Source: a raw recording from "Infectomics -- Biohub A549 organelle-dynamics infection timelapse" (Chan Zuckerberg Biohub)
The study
Live A549 human lung adenocarcinoma cells carrying a fluorescent organelle reporter and a viral-infection sensor are filmed on the Mantis label-free and light-sheet microscope, with or without virus. This marker was filmed in uninfected controls (8 fields) and with dengue virus, MOI 5 (8 fields).

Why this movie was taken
It is one field of the collection, dengue virus at MOI 5, well C2; it was not chosen for what it shows and may be uneventful. Top panel: fluorescence, green = TOMM20 (mitochondria), magenta = mCherry infection sensor. From general knowledge, not the record, such sensors are anchored in the endoplasmic reticulum and move into the nucleus once cut by the viral protease. Bottom panel: label-free phase of the same field, one plane. 125 frames, 10 min apart, from 4 h to 24.67 h after infection (archive's 'hours post perturbation' taken as the first frame); 0.185 µm per pixel. Fluorescence is a projection that may not span the cells' whole depth, at fixed contrast with gamma 0.7; the brightest parts can saturate. No correction for bleaching, drift or focus. Fields of one well can overlap.

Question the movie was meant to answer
Over this period, do the sensor's location and brightness, the mitochondria, and the cells' shape and number change, and if so when and in which cells?

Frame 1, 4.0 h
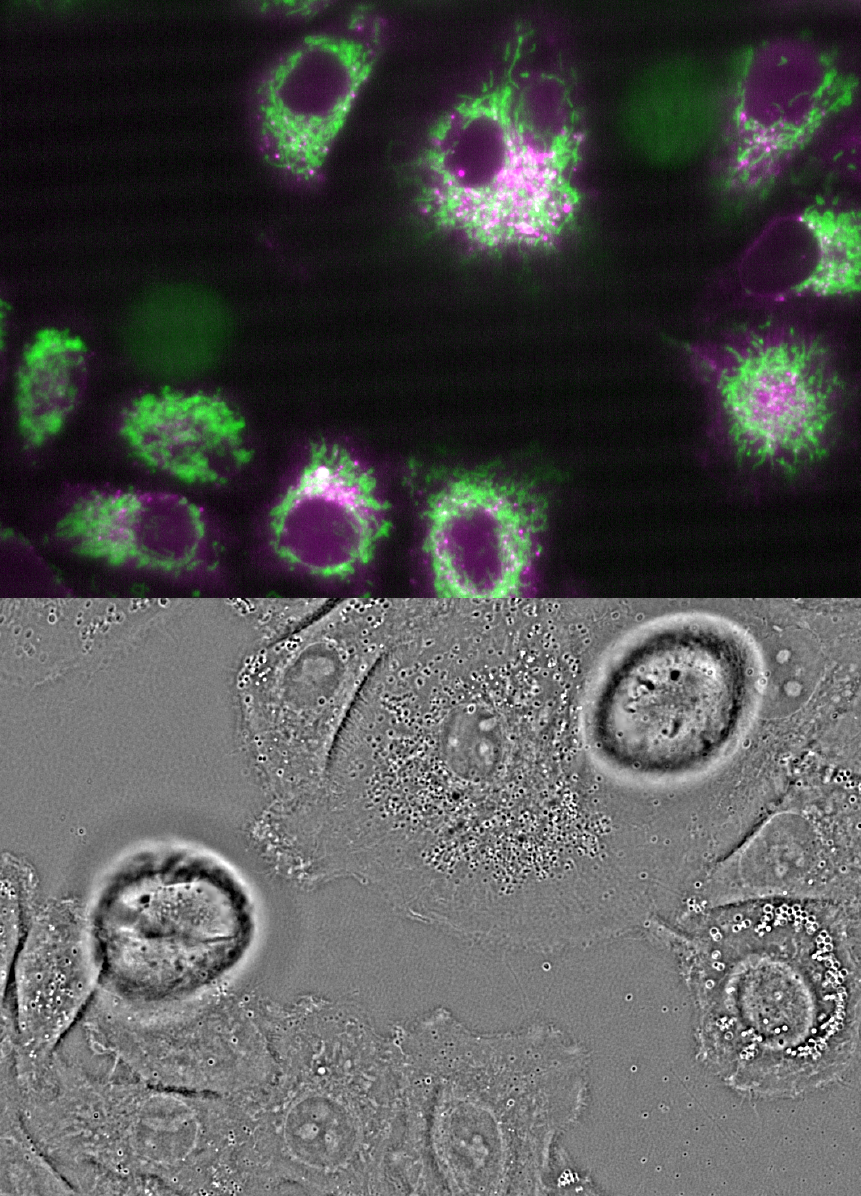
These are A549 lung carcinoma cells, flat and spread, four hours after dengue virus was added. Dengue generally enters by endocytosis, releases its RNA and has it translated at the ER, where the viral NS2B-NS3 protease cuts the new polyprotein. If the sensor works as such reporters usually do, that protease would also free mCherry from its ER anchor, so rising nuclear mCherry would mark cells making viral protein. TOMM20, an outer-membrane import receptor, shows whether the mitochondrial network holds its shape meanwhile.

Protease activity is probably still low: with a similar ER-anchored reporter, nuclear signal began about 8 h after dengue infection (PMC9640912). Most nuclei are no brighter than the cytoplasm around them, as in uninfected cells; only the elongated upper-right cell's nucleus is slightly brighter. The sensor is strongest beside the nucleus, partly as puncta, especially in the large granule-rich cell; the puncta may be lysosomes, where mCherry resists degradation. The dim nuclear signal is the baseline to beat and could be leak or overlying ER. Mitochondria form dense networks of short threads around the nuclei, reaching outward in the large cell. Most spread cells look healthy, with clear nucleoli. Two cells are rounded up and give only a blurred TOMM20 glow, probably because they rise above the imaged depth. The one on the left has a band across its middle, suggesting mitosis, but detachment or death remains possible for both.

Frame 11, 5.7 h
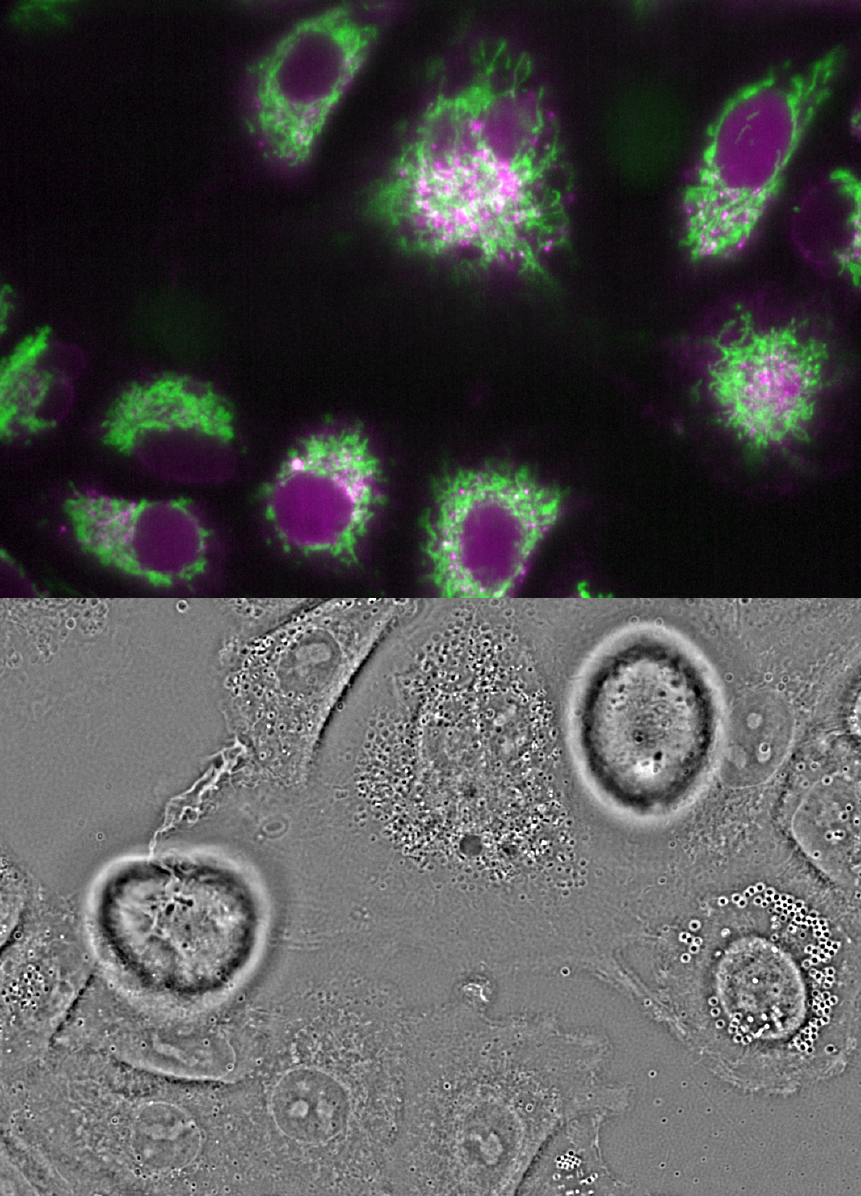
The sensor is starting to leave the cytoplasm for the nucleus, which is probably the first sign of dengue protease activity. mCherry in the elongated upper-right cell's nucleus nearly doubles by 5.7 h and now exceeds its cytoplasm about threefold. In several cells along the bottom the nucleus gains more modestly while the cytoplasm around it dims. A change in imaged depth, suggested by the fading TOMM20 glow of the rounded cells, would not easily produce that opposite movement, and uninfected cells filmed in another well keep nuclei darker than their cytoplasm. The timing is early for such a reporter, about 8 h in U2OS cells (PMC9640912), so some basal leak may contribute.

Neither rounded cell has divided or respread in 1.7 h, longer than a typical mitosis, so my earlier mitosis reading of the left one is weaker; arrest or dying is now more plausible.

Spread cells remain active. Ruffled membrane comes and goes around the large granular cell, probably actin-driven. Its mitochondria extend, then draw in and cover one of its nuclei, while a thin mitochondria-bearing process between it and the droplet-rich cell disappears. Mitochondria in the cell below the left rounded one gather into a crescent beside its nucleus. The networks stay threadlike, with no general fragmentation.

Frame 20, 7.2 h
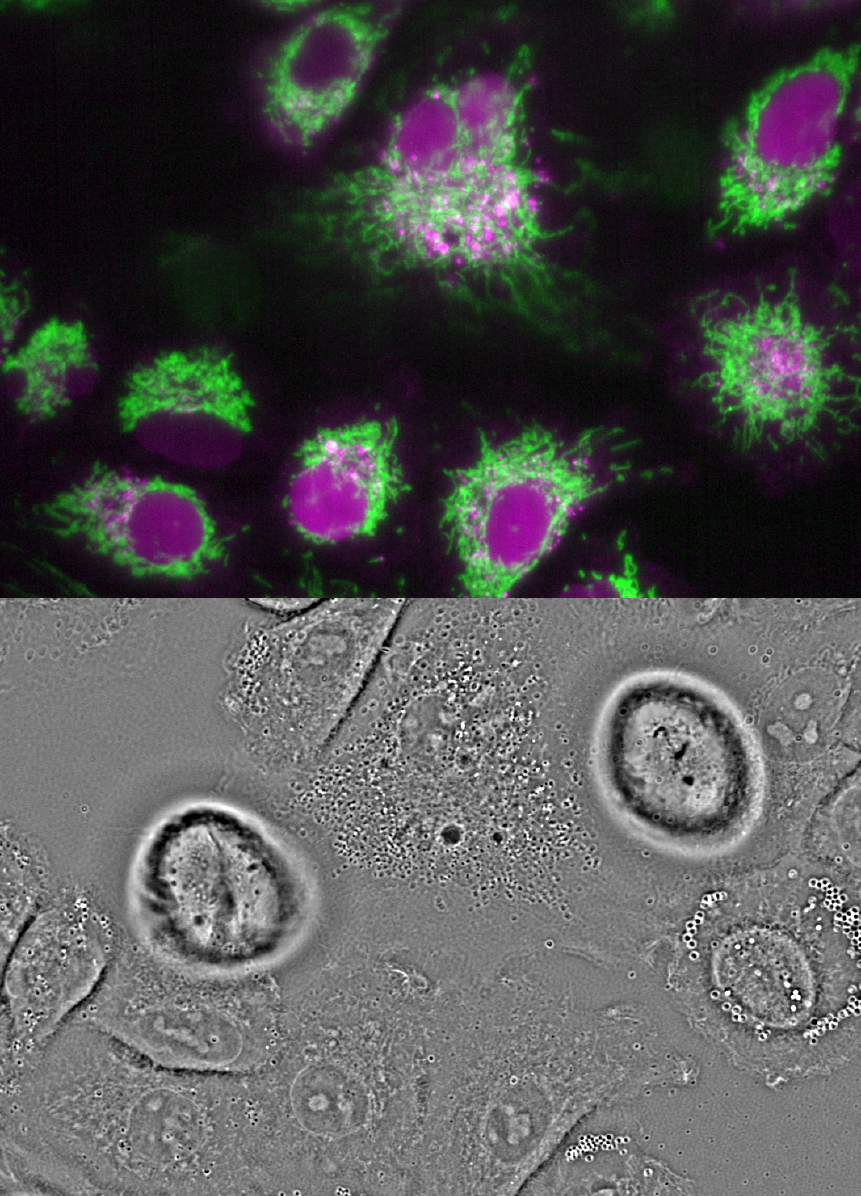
Sensor relocation into the nucleus continues, at a different pace in each cell, as expected if infections become productive at different times. By about 7 h nuclear mCherry is roughly four to five times the surrounding cytoplasm in the upper-right and central bottom cells and about three times in the bottom-left cell, while the cytoplasm dims. The upper-left cell is still near parity and the crescent-mitochondria cell only just above it. Total mCherry in the field barely changes, so this is movement of existing sensor more than new synthesis. Uninfected cells show no such shift, which makes protease release probable, though the movie does not image the enzyme.

The large granular cell flattens and spreads, and its granules fan out over a wider base while thin mitochondrial threads reach past the granule mass. This is probably organelle transport along microtubules into new cytoplasm. The threads also lengthen in the droplet-rich cell and the bottom-centre cell, though a focal shift toward the cell base could exaggerate this. The droplet-rich cell also redistributes its droplets from one side toward both edges. No network fragments. The large cell shows at least two sensor-gaining nuclei, so it is probably binucleate, though overlap of two cells is possible.

Both rounded cells keep turning without dividing or respreading, now over 3 h, suggesting loose attachment and making normal mitosis unlikely.

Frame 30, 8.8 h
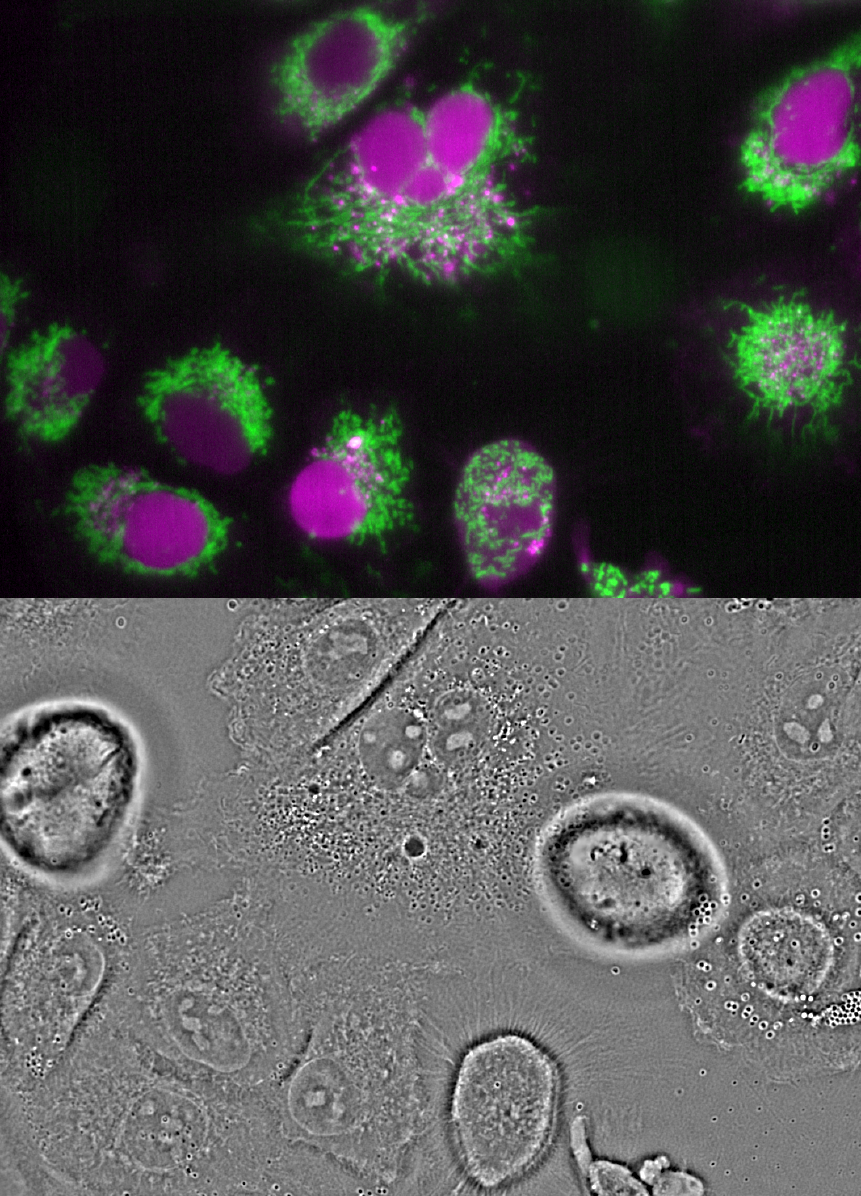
The bottom-centre cell has probably entered mitosis. At 8.7 h it is still spread, but mCherry has already spilled from its nucleus into the cytoplasm; by 8.8 h it has rounded up, leaving radiating retraction fibres. Its nuclear outline and nucleoli are gone, and its mitochondria have broken into short pieces around a mitochondria-poor centre. Envelope breakdown explains the spill and shows that the nuclear mCherry was largely soluble, as sensor cut from its ER anchor should be. This fragmentation fits normal mitotic fission; early death is less likely, as the cell has no blebs. Its neighbour at the lower edge also rounds and blebs with clumped mitochondria; it may be dividing or dying, and too little of it is in view to tell.

The large cell's nuclei brighten further and a small third one emerges between them, so it is probably multinucleate. Its mitochondrial process toward the droplet-rich cell withdraws after 8.5 h, while that cell's own network becomes more compact. The upper-left and crescent-mitochondria cells remain dimmer, but in both the nucleus now exceeds the cytoplasm, so they too appear to be relocating sensor, from a smaller or later-released pool. Both old rounded cells shift position without dividing.

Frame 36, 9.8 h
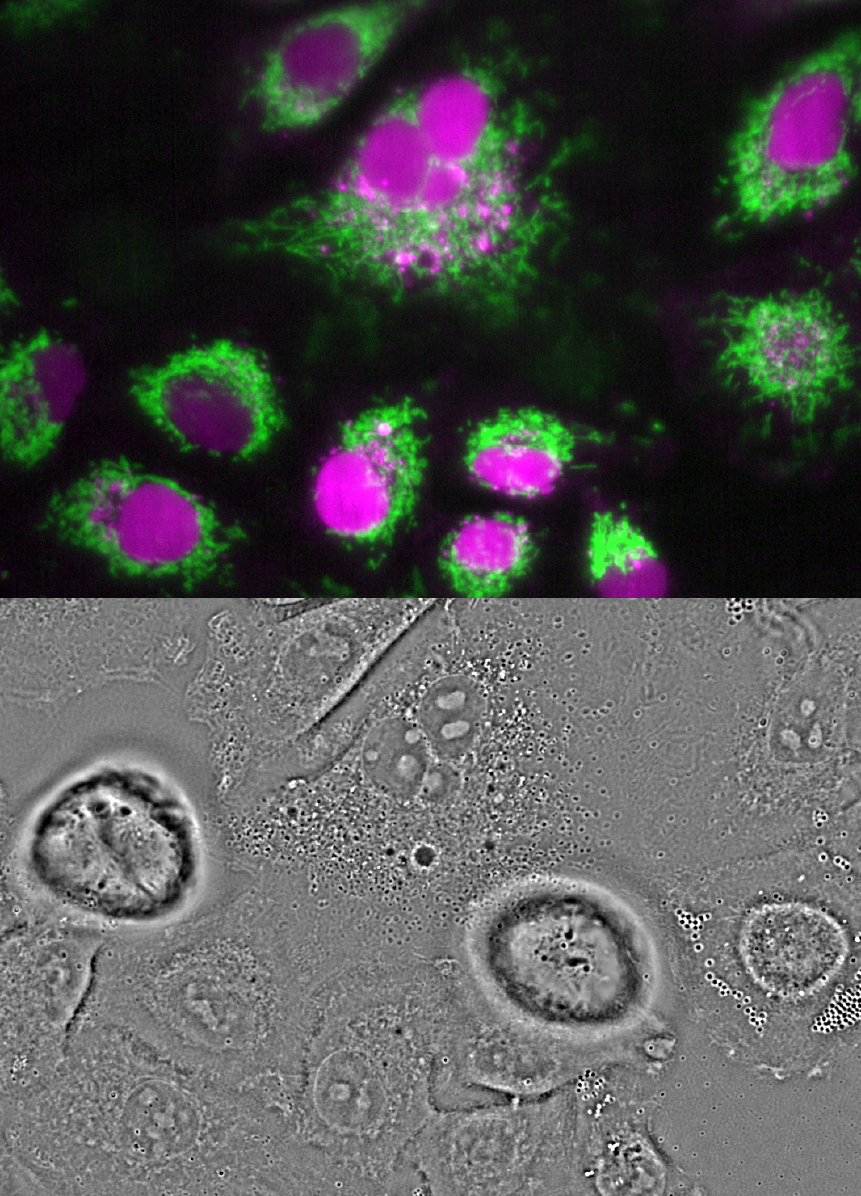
The bottom-centre cell has completed mitosis, so productive division continues in this dengue-exposed culture. Its mitochondria surround a clear, plate-shaped zone at 9.0 h, probably the aligned chromosomes. The cell furrows across by 9.2 h, and by 9.3 h two daughters are respreading, still joined by a narrow bridge. Each inherits short mitochondria, which gather beside its nucleus and begin sending out threads by 9.7 h.

Sensor is spread through the dividing cell at 9.2 h, begins concentrating in the daughters' nuclei by 9.3 h and is nearly all nuclear by 9.7 h. That speed fits soluble mCherry, already freed before division, being re-imported once envelopes re-form.

Among non-dividing cells relocation goes further: the central bottom cell's nucleus brightens by roughly half in this hour to about ten times its cytoplasm, and even the dim upper-left nucleus reaches twice its surroundings. Uninfected nuclei stay dark over the same hours, so dengue protease release remains the best reading.

The blebbing lower-edge neighbour flattens and shows a sensor-filled nucleus; it was probably finishing division. The large cell's mitochondria extend outward again. Both old rounded cells wander without dividing.

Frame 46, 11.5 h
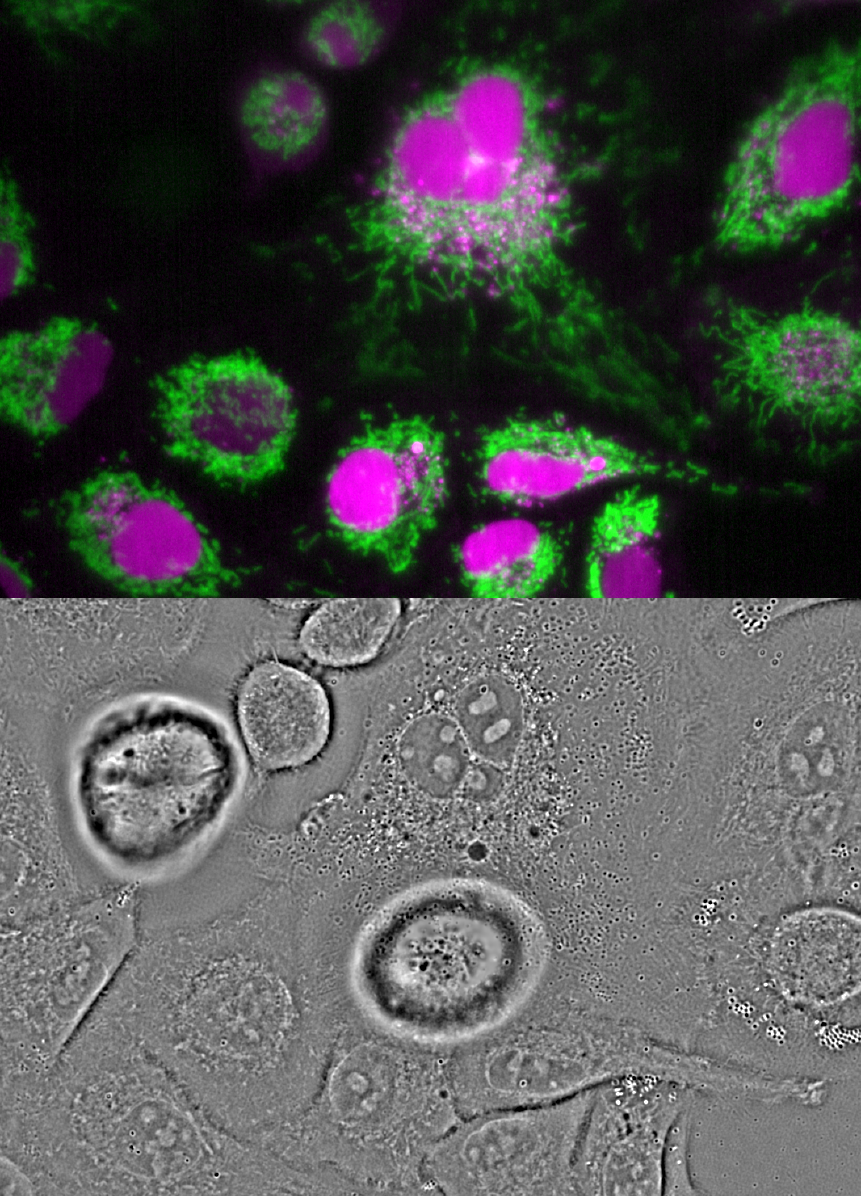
The dim-sensor upper-left cell has divided, so both brighter and dimmer cells in this culture can complete mitosis. It is still spread at 10.7 h, contracts to a teardrop by 11.0 h, is round with retraction fibres by 11.2 h, and is two compact daughters by 11.5 h. Just before division its nucleus held about three times the mCherry of its cytoplasm; that signal then spreads through the cell, as expected of a soluble pool, and one daughter may already be re-importing it.

The large multinucleate cell probably repolarises: its leftward extension withdraws while a broad fan of mitochondrial threads grows toward the lower right from about 10.7 h. The rounded cell drifting off that area may partly unmask the fan. The upper bottom-centre daughter also sends out a long process, with mitochondria strung along it.

The crescent-mitochondria cell's network now encircles and partly overlies its nucleus, which stays dim. The bright bottom nuclei level off near the top of the display range, so further release there could be hidden, while the upper-right nucleus holds steady well below it: most of its sensor has probably already moved.

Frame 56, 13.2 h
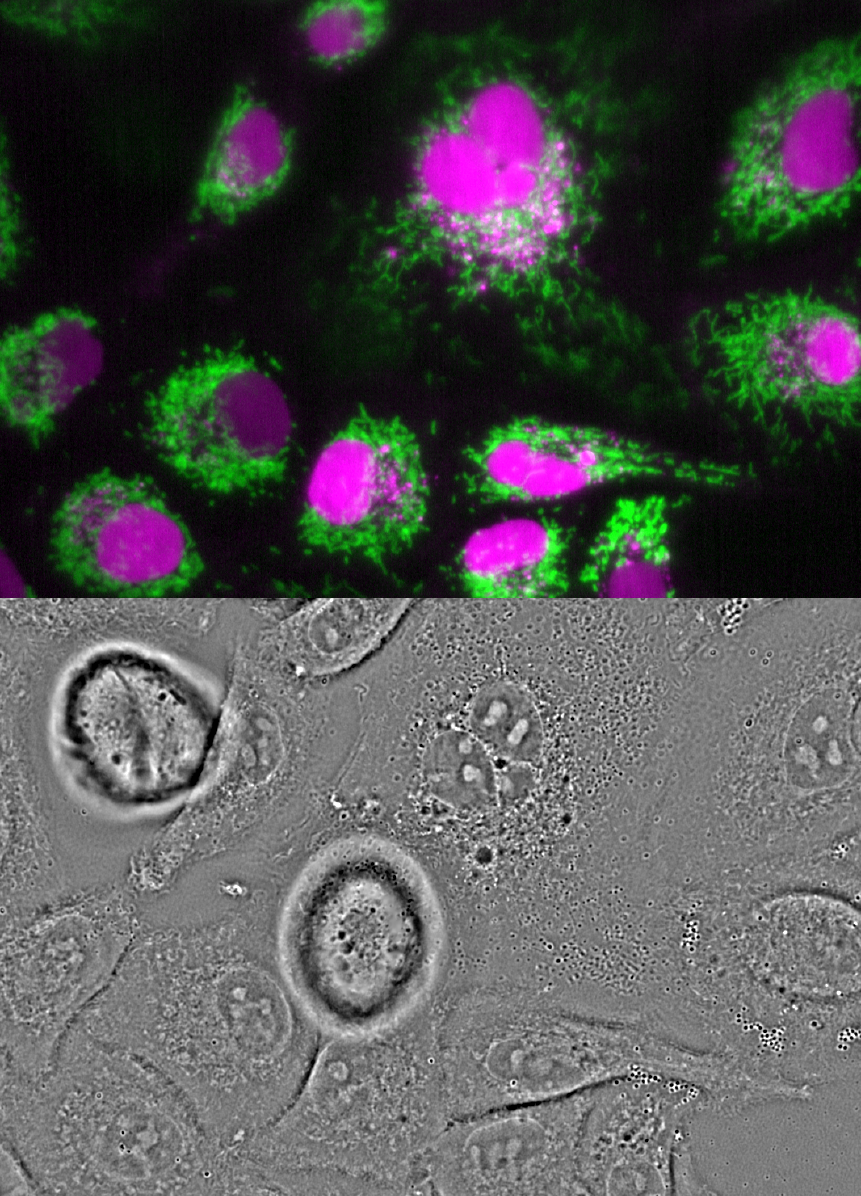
The upper-left cell's two daughters are returning to interphase. Both regain a sensor-filled nucleus by 11.8 h, then spread, and by 13.2 h they show nucleoli; the lower one elongates along the old rounded cell. This rapid recovery supports re-import of an already soluble mCherry pool rather than fresh cleavage in that half hour.

A bright nucleus appears in the droplet-rich cell at the right edge, its mCherry climbing about threefold between 11.5 and 12.7 h. This is not just a nucleus sliding in from outside: the cell's raised, rounded centre was fully in view before 11.0 h without any nuclear glow, and its outline flattens as the nucleus appears. The nucleus probably sinks into the imaged depth as the domed cell spreads; a rapid late release of sensor could add to it, so I do not count it as a clean switch-on.

In the crescent-mitochondria cell, the nucleus shifts to one side and the mitochondria regather on the other by 12.3 h, making last interval's encirclement temporary. Its nucleus remains dim.

The large cell's lower-right mitochondrial fan thins after 12.0 h. Other threads radiate downward near 12.8 h, then shorten or fade, consistent with reversible transport, though focus may contribute. No network shows sustained fragmentation. Both rounded cells still wander undivided.

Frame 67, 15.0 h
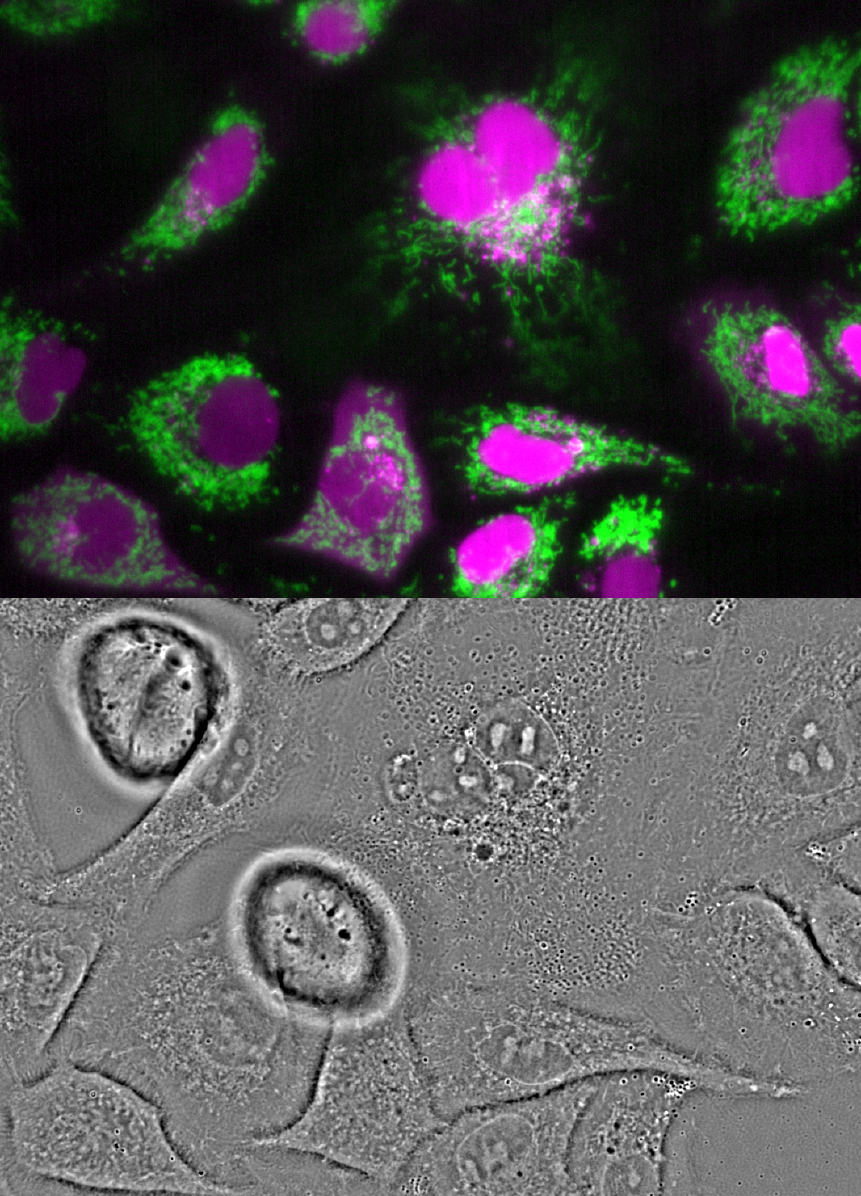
The droplet-rich cell at the right edge has divided, and two bottom-row cells are probably starting to. The droplet-rich cell still has a sensor-filled nucleus at 14.0 h, but by 14.3 h it is round, with short mitochondria scattered through it and mCherry spread throughout. Two daughters are respreading at 14.7 h, and both have concentrated mCherry in their nuclei by 15.0 h, again fitting re-import of a soluble pool rather than new dengue protease cleavage.

Between 14.7 and 15.0 h, the bottom-left cell and the cell beneath the central rounded one lose their bright nuclear sensor, mCherry floods their cytoplasm, and their edges contract. Their nuclear outlines and nucleoli also fade in phase, so mitotic envelope breakdown is likely; nuclear leakage in dying cells is possible, though neither blebs.

The large cell's lower mitochondrial threads lengthen from 13.8 h, then thin by 15.0 h, another reversible excursion. The crescent-mitochondria nucleus remains dim, and both old rounded cells stay undivided.

